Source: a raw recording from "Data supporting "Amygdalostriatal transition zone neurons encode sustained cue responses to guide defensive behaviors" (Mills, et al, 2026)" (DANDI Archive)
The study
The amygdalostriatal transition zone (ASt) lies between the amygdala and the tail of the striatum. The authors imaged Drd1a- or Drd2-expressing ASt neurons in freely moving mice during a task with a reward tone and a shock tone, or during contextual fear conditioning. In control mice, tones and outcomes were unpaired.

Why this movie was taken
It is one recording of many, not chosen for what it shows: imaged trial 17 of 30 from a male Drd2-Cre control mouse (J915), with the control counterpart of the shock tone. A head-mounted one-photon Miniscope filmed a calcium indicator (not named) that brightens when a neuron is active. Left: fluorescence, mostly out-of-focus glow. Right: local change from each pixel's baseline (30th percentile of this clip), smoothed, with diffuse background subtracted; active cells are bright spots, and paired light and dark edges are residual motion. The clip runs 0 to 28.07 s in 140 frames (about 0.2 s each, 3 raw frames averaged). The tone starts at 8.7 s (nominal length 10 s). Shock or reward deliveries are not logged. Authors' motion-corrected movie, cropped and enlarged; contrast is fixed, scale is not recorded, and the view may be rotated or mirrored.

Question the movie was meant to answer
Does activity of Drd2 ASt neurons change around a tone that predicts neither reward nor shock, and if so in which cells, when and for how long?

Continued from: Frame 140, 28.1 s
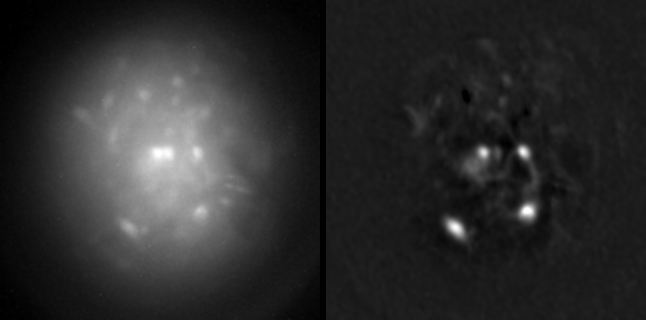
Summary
Drd2 ASt neurons are probably mostly GABAergic spiny projection cells, which in other striatal regions stay quiet until convergent excitation makes them fire. Spiking admits calcium, and the indicator shows a quick rise and a slower decay lasting seconds.

Activity was sparse throughout. Three cells were already decaying at 0.0 s. Others peaked at 1.0, 2.4, 3.2 and 4.6 s while the mouse was moving on and off. An upper neuron and an out-of-focus neuron with radiating dendrites then fired together from about 7.3 s, before the tone. From 8.7 to 12.5 s calcium mostly cleared and no clear new burst began. Cells fired at 13-16 s and at 18.4-18.6 s, and one fired again at 19.6 s. From 20.8-21.0 s, after the nominal tone end at 18.7 s, three cells rose together: a lower soma briefly, one member of the central pair and an upper soma for longer. An elongated lower neuron followed from about 23.8 s, then two more from about 26 s, still bright at the end.

The same cells came back: a lower-edge neuron fired at 1.0, 18.6 and 19.6 s, and a small upper soma peaked near 4.6, 15.5 and 22.6 s.

Overhead tracking shows the mouse moving until about 5.6 s and almost still afterwards, so locomotion did not drive the later bursts. Field shifts at 7.3-8.5 s and 25.4 s, and a smaller one near 21-22 s, complicated the weaker changes.

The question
This movie answers partly. Individual Drd2 neurons changed activity around the tone, but nothing ties those changes to the sound. No population response followed onset. One faint spot stepped up within about 0.2 s of onset, with a gain a quarter or less of the earlier bursts, and was almost lost by 10.3 s; it is the only candidate. The brightest cell at 12.5 s had begun rising before the tone. Staggered bursts at 13-16 s and 18.4 s came late in the tone, two of them in cells that had also fired before it. The strongest post-tone activity began two seconds or more after the nominal end and lasted seconds. In one trial of a mouse trained with a shock-predicting tone, several cells brightened together within about half a second of onset, so a response of that kind can be seen with this method. A single trial with field shifts and no outcome log cannot exclude weak or inconsistent responses.

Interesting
1. Some neurons are recruited repeatedly. Besides the two cells above, the compact lower soma and the soma right of the central pair, bright at 28.1 s, sit exactly where two sources were decaying at 0.0 s; the elongated soma only roughly matches an earlier patch. The late pair could share input. Confidence is high for the identity of the four matched cells and low for a group. Test: register cells across all 30 trials and compare co-activity with shuffled data.

2. A rounded glow beside the central pair brightened at 7.3-8.5 s and again from 25.4 s, at the same place. Radiating processes without dark edges, and a glow still at two-fifths of its peak at 12.5 s when the field had slid back, suggest one out-of-focus neuron. Both episodes came with a field shift while the tracked body was still, so the shift may be head movement, or the bright neuron may have biased image alignment. Confidence is moderate for a neuron and low for the cause of the shift. Test: accelerometry, a calcium-independent fluorophore and realignment that leaves this cell out.

3. A curved process meets the active right-hand soma at 28.1 s and persisted as motion edges faded. It may be a dendrite filling with calcium, though a vessel is possible. Confidence is moderate. Test: high-resolution imaging with vessel labelling, and choline acetyltransferase staining of the cells with conspicuous processes.

